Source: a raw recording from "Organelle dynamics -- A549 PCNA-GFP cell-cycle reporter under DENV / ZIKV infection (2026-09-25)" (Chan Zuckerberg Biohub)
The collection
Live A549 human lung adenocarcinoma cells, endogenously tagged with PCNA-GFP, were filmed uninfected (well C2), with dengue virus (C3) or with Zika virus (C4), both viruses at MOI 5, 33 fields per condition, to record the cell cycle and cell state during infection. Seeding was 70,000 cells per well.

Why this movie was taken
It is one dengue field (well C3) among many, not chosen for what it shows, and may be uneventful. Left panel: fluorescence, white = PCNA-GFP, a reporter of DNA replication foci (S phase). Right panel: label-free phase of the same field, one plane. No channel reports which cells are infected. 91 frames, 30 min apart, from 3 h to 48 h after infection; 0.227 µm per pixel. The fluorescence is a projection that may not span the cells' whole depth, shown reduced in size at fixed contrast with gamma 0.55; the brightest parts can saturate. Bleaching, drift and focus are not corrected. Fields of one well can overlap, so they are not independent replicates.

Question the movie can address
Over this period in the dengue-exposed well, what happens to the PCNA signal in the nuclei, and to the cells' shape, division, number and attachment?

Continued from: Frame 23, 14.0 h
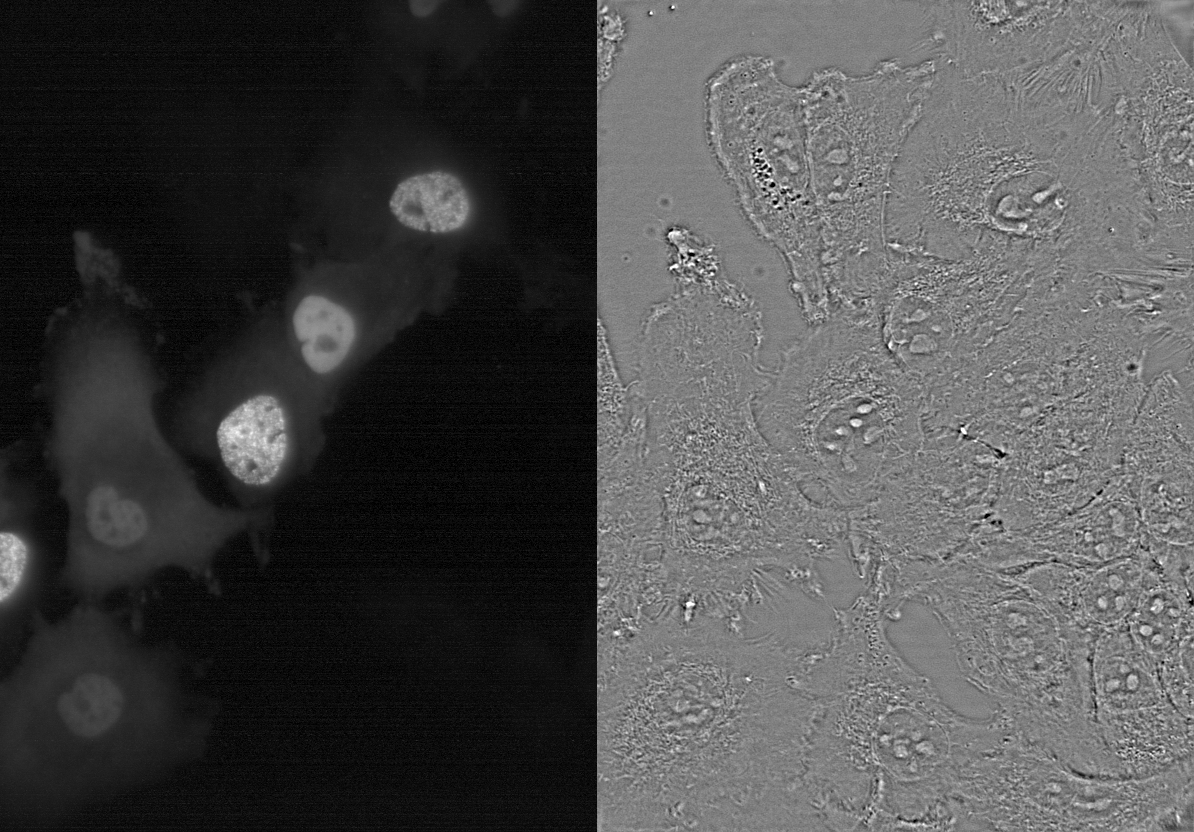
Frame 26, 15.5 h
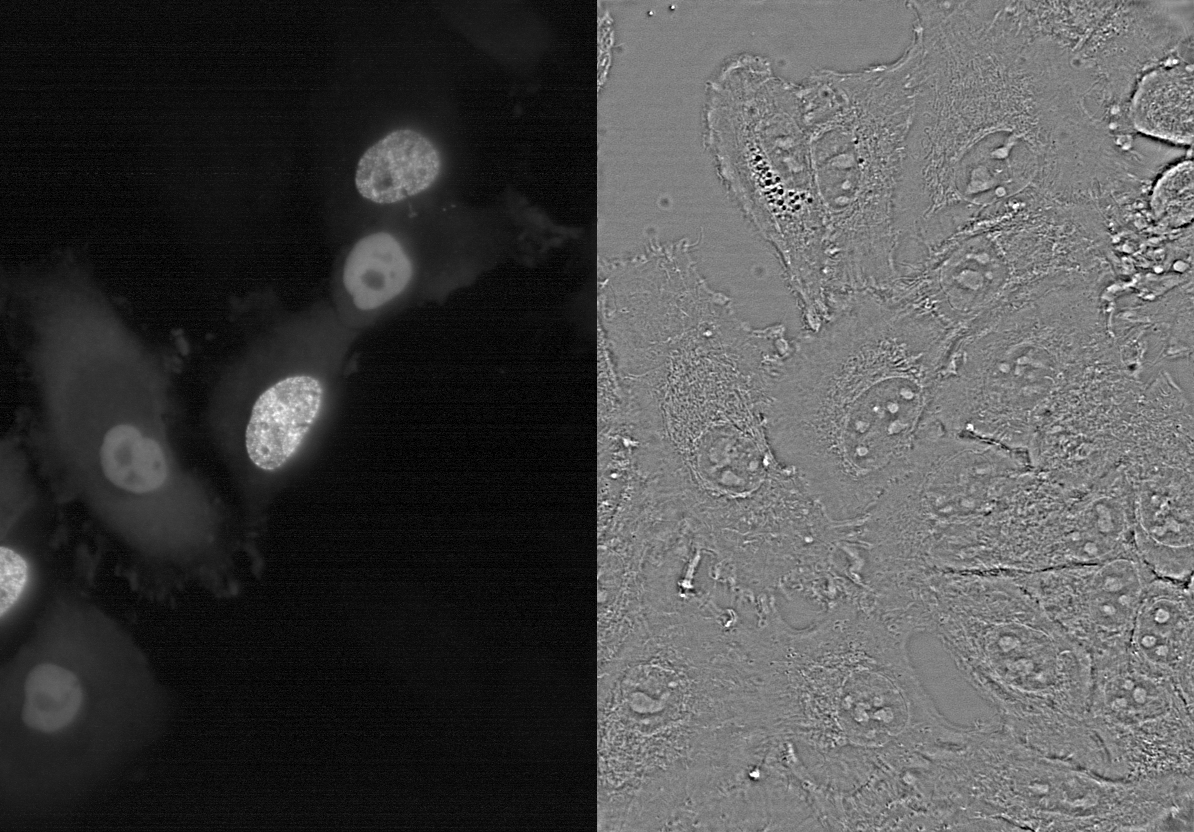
The newest daughters establish early G1. They keep spreading, and PCNA rises in their nuclei relative to cytoplasm between 14.0 and 15.5 h, so import through intact envelopes is still catching up. Several small nucleoli give way to fewer, larger ones, probably as reforming nucleoli fuse. The upper daughter's nucleus stays indented but whole, favouring ordinary post-mitotic reshaping over a segregation error.

The two S-phase nuclei are still replicating at least five hours after their foci appeared. The lower keeps dense foci, slightly more clumped, while the upper becomes patchier and dimmer; this may be an approach to mid S, but neither has a late pattern. The smooth nucleus between them remains unreplicating while its cell pushes out a ruffled lamella.

In the GFP-poor population, one cell shows paired bands at 15.0 h, probably anaphase, and that region is flat again half an hour later. At the edge, a rounded cell is followed by two blebbing bodies, probably daughters, although death cannot be excluded. Cycling therefore continues in this dengue-exposed field.

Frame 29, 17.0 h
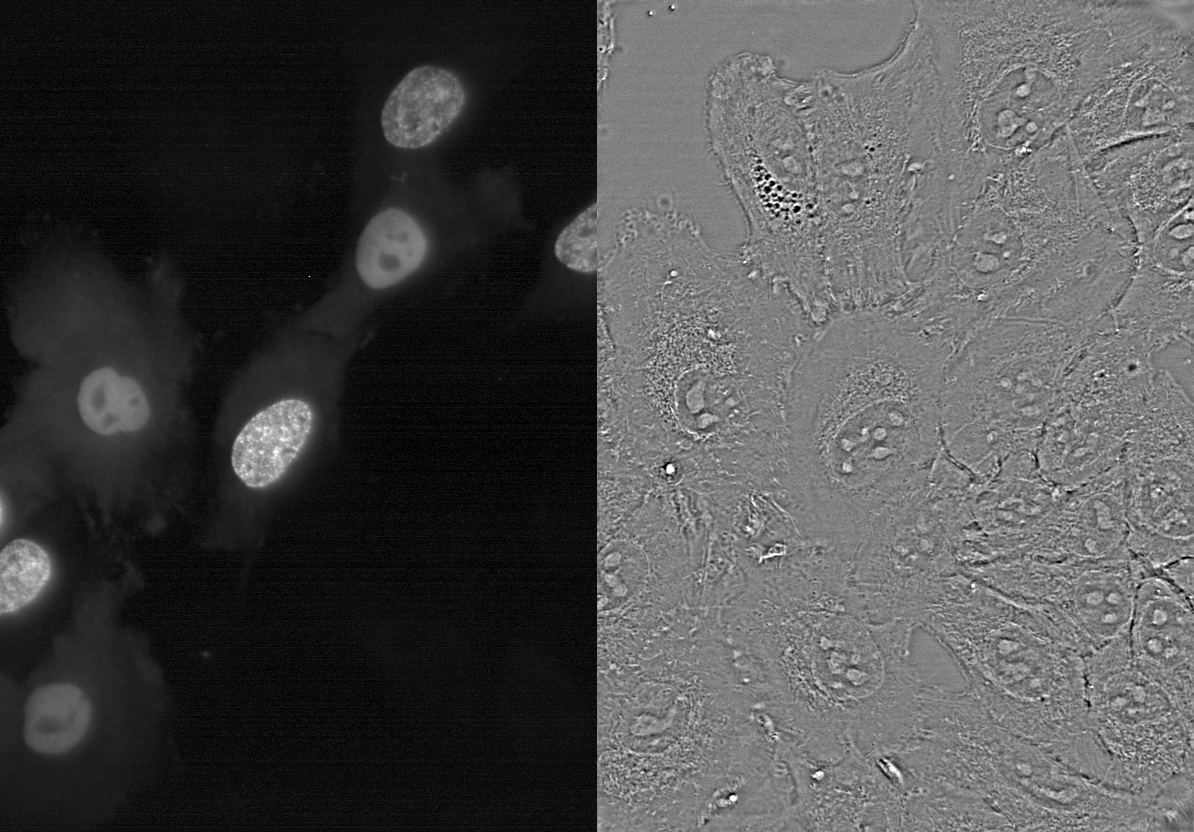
The two replicating nuclei are moving gradually into mid S rather than stalling. The lower one gathers PCNA into brighter, more clumped foci by 17.0 h, and the upper one shows more distinct foci along its rim, as expected when replication shifts toward peripheral and perinucleolar chromatin. Both have replicated for about 7–8 h without reaching a clear late pattern, but that is not obviously abnormal and cannot be pinned on dengue. The smooth nucleus between them is still outside S, and another focal nucleus migrates in at the far edge.

The newest daughters move apart in G1. The upper one gathers a ruffled protrusion at its front at 16.5 h, which flattens into a lamella by 17.0 h while its rear pulls on retraction fibres. Its nucleus is still lobed, so that shape is more persistent than I implied, though the envelope looks intact.

The edge bodies I could not separate from death flatten into spread cells with nucleoli, supporting division. Neighbours also narrow the gap in the monolayer, so adhesion remains intact.

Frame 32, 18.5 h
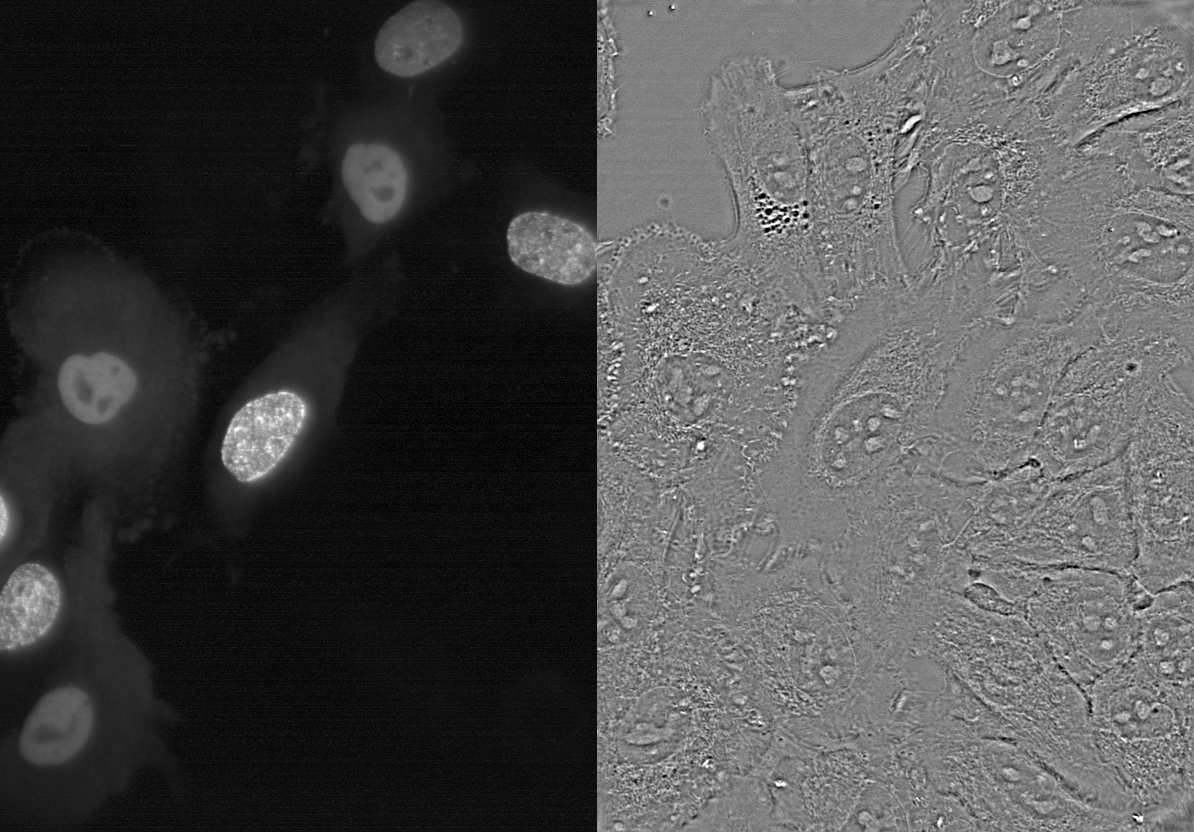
The two replicating nuclei separate in their S-phase progress. The lower one carries PCNA into a nearly continuous rim by 18.0–18.5 h, with an interior mesh of foci, as expected in mid S when chromatin at the lamina is copied. The upper one has crisp foci and a rim at 18.0 h, then abruptly loses contrast by 18.5 h, keeping a few specks. Completion of S phase is unlikely: only about 8.5 h have passed since its foci appeared, against roughly 12.5–17 h in uninfected fields of this experiment. PCNA foci are normally largest just before S phase ends [PMC5464964], but no coarse late pattern was seen. Replication may have slowed, or focus shifted. The nucleus migrating in at the side is densely focal with a marked rim, so it is also in S.

The smooth cell between them still has no foci. It ruffles and retracts from its lower neighbour, opening a gap as its body moves away. Its nucleus creases at 18.0 h and recovers by 18.5 h, probably reflecting cytoskeletal strain on an intact envelope.

The upper daughter spreads a broad, rounded lamella. No new division, death or detachment appears, so dengue exposure still shows no evident damage here.

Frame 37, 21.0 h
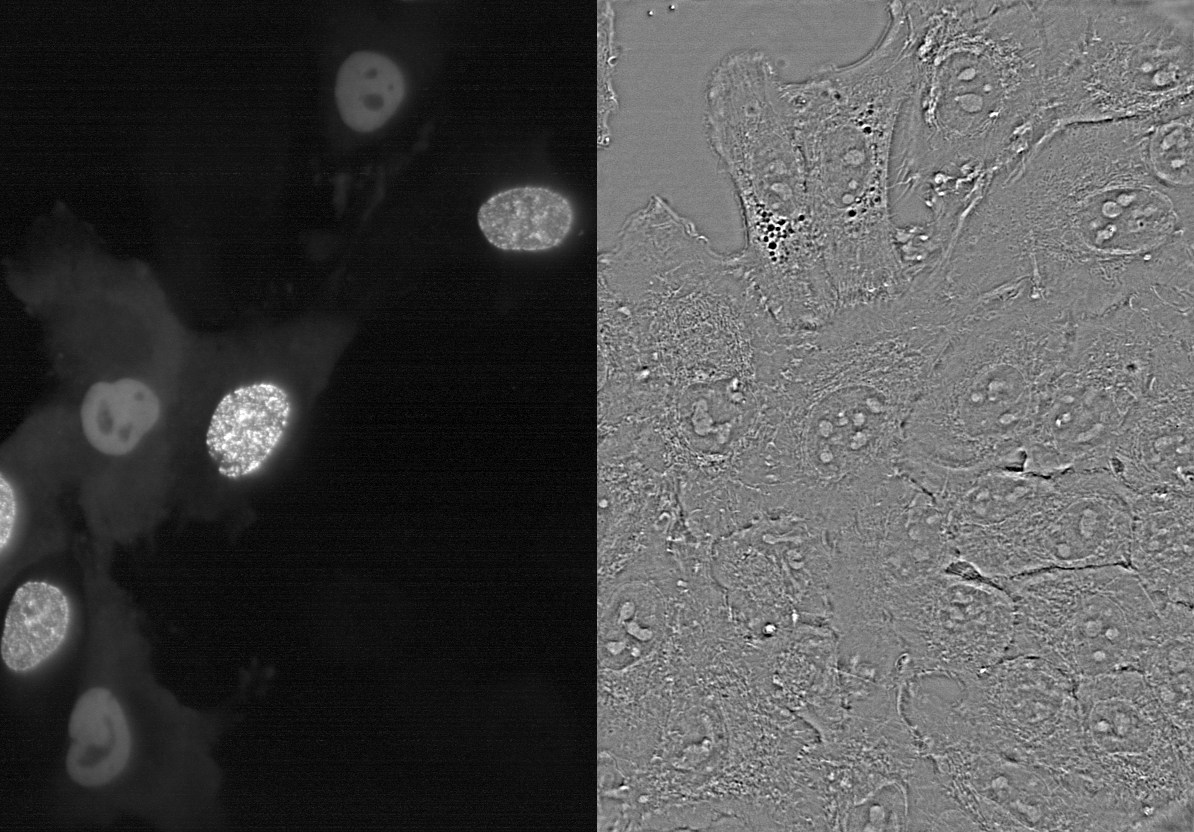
The central replicating cell advances from mid toward late S phase. Its PCNA rim and interior mesh resolve into brighter, more discrete clusters by 20.5–21.0 h, probably as clamps concentrate on later-replicating heterochromatin. It is still copying DNA about 11.5 h after its foci appeared, so S phase is progressing. The cell by the side edge keeps its foci and marked rim, with somewhat clearer interior clusters by 21.0 h. The upper nucleus still shows faint specks at 19.5 h as it migrates out, so it had not clearly finished S phase.

The smooth-nucleus cell moves away without acquiring foci, leaving faint GFP-containing strands, probably retraction remnants. The newest daughters remain focus-free in G1 about 7.5 h after division; the lobed one extends cytoplasm toward the central cell.

GFP-poor cells also keep cycling. One is rounded on retraction fibres at 19.0 h and gone as a rounded cell by 19.5 h. Another rounds at 20.0 h, then two granular bodies, probably daughters, flatten by 21.0 h. Dengue exposure has not visibly blocked mitotic entry or re-adhesion.

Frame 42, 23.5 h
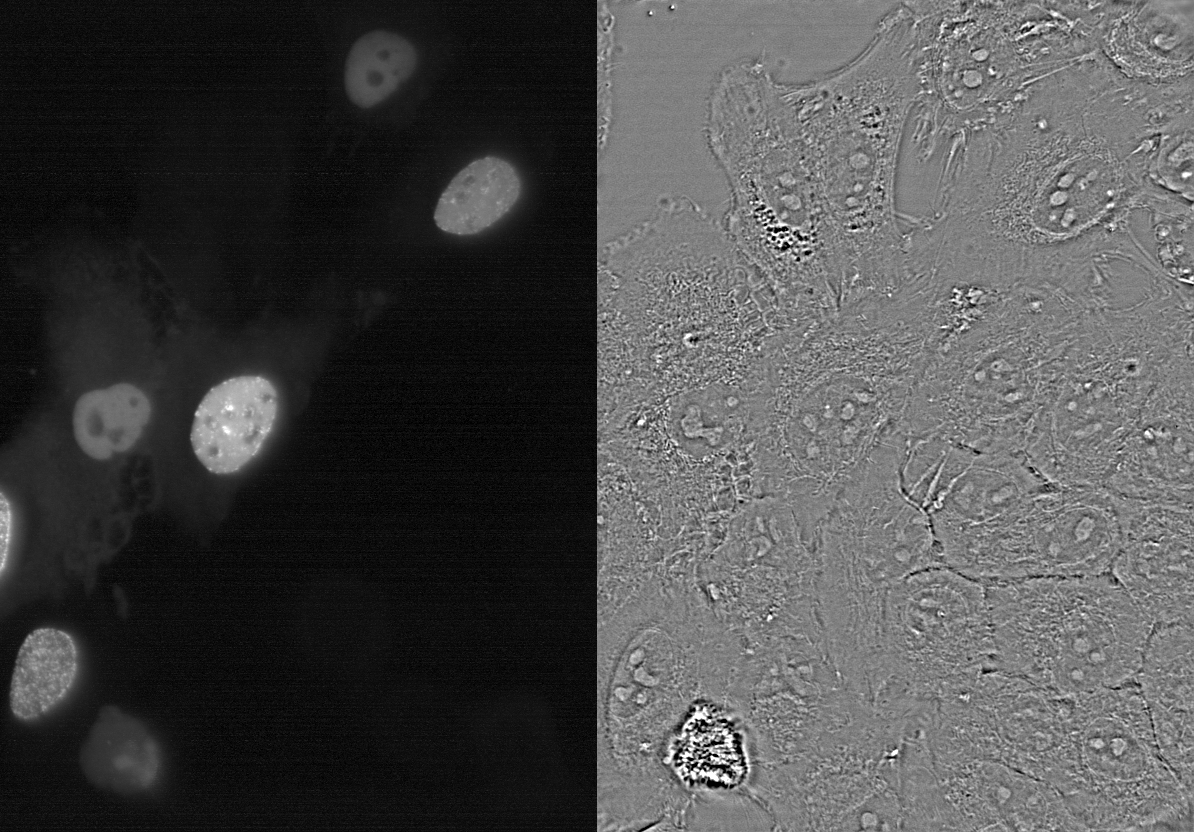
One of the newest daughters dies about 9 h after its division, the first convincing death among the labelled cells. It is still spread at 22.0 h, but by 22.5 h its cortex contracts violently, pulling on retraction fibres while the nucleus crumples. By 23.0 h it is a mass of blebs, and by 23.5 h a compact body with dim PCNA. It showed no replication foci or metaphase plate beforehand, so this is probably apoptosis rather than mitosis. Its lobed sister stays attached, but from 22.0 h its cytoplasm fills with PCNA-excluding vacuoles. Dengue, shared stress or a faulty division could each explain the pair's fate; no infection marker separates them.

The central cell is in late S phase, about 14 h after replication began. Its clamps gather into coarse foci by 22.0–22.5 h, then from 23.0 h many foci weaken into a brighter diffuse pool while several clumps persist, so replication is not shown to be finished. The upper replicating nucleus loses contrast too by 23.5 h, without a coarse late pattern. Replication may have slowed in both, or their imaged depth shifted; the lower side-edge nucleus keeps its foci, so the whole field did not defocus. The surrounding monolayer remains largely attached.

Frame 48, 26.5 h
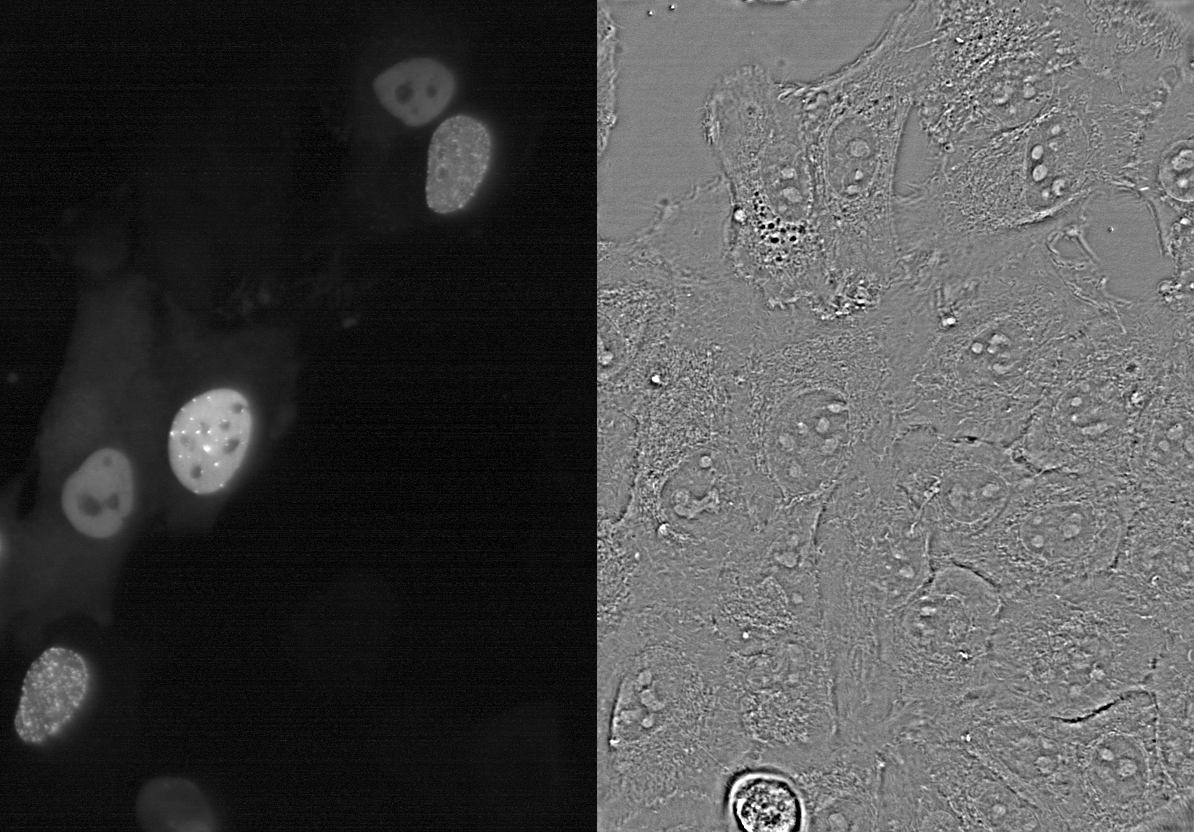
The central cell is finishing S phase. Its focal signal stays weak until 25.0 h, then sharpens into many bright clusters at 25.5–26.0 h, and by 26.5 h collapses to a few crisp points in a bright diffuse pool, as expected when clamps unload from the last heterochromatin. That is about 17 h after replication began, at the upper end of the 12.5–17 h seen in uninfected fields of this experiment, so the length alone does not indicate a viral block. The upper replicating nucleus, smooth from 23.5 to 25.5 h, shows a foci mesh and rim again by 26.0–26.5 h, so it is still in S. The lower side-edge nucleus kept its foci throughout, which argues against defocus of the whole field; a passing slowdown of replication in the other two, or a local depth change, could explain the gap. That lower nucleus now coarsens its foci, advancing toward late S.

The vacuoles of the lobed sister clear by about 24.5 h, PCNA fills its cytoplasm evenly, and its still focus-free nucleus becomes rounder. Its vacuolation has subsided, but whether the cell has recovered is open. Its dead sibling condenses into a smooth-edged, refractile body with dim PCNA and does not re-spread, which supports death.

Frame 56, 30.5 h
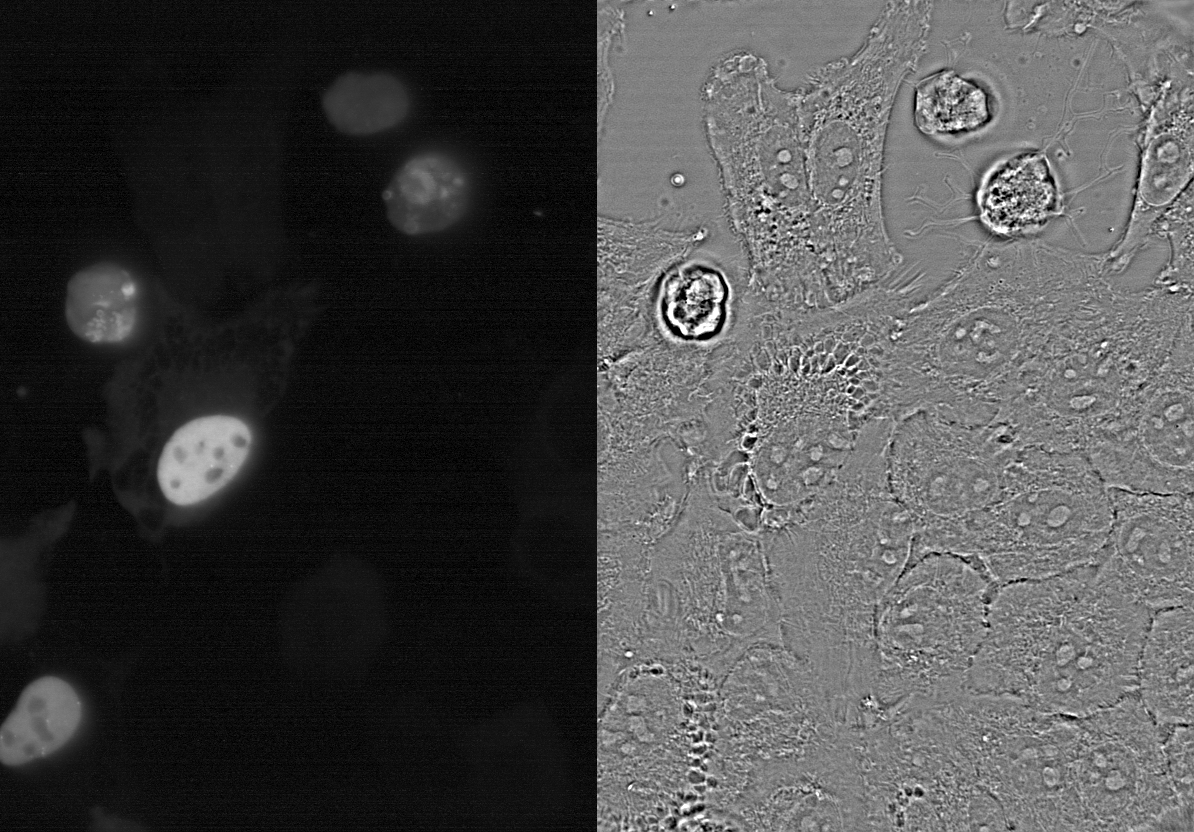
Death now spreads among the labelled cells. Both upper ones collapse by 27.0 h, within half an hour of being spread: one replicating, the other smooth, a daughter of the second division that had shown no foci for about 20 h. They become a blebbing mass with broken PCNA, then by 28.5 h two rounded bodies, one with clumps and a ring of PCNA, the other diffuse. The lobed sister follows by 27.5 h, blebbing and then compacting, about 5.5 h after its vacuoles first appeared, so their clearance had not meant safety. Contraction, blebbing and nuclear breakdown fit apoptosis, though no caspase marker confirms it.

The central cell completes S phase, nearly losing its foci by 27.0 h, but stays in an apparent G2 for over 3 h without mitosis. From about 29.5 h PCNA-excluding vacuoles ring its cytoplasm. The lower edge cell, probably its sister, passes from coarse late foci at 29.0 h to diffuse PCNA by 30.5 h, ending an S phase of about 20 h, with vacuoles alongside it. Flavivirus stress on ER membranes could cause this, but infection is unmarked. Most GFP-poor cells stay flat and attached, so susceptibility may differ between them.

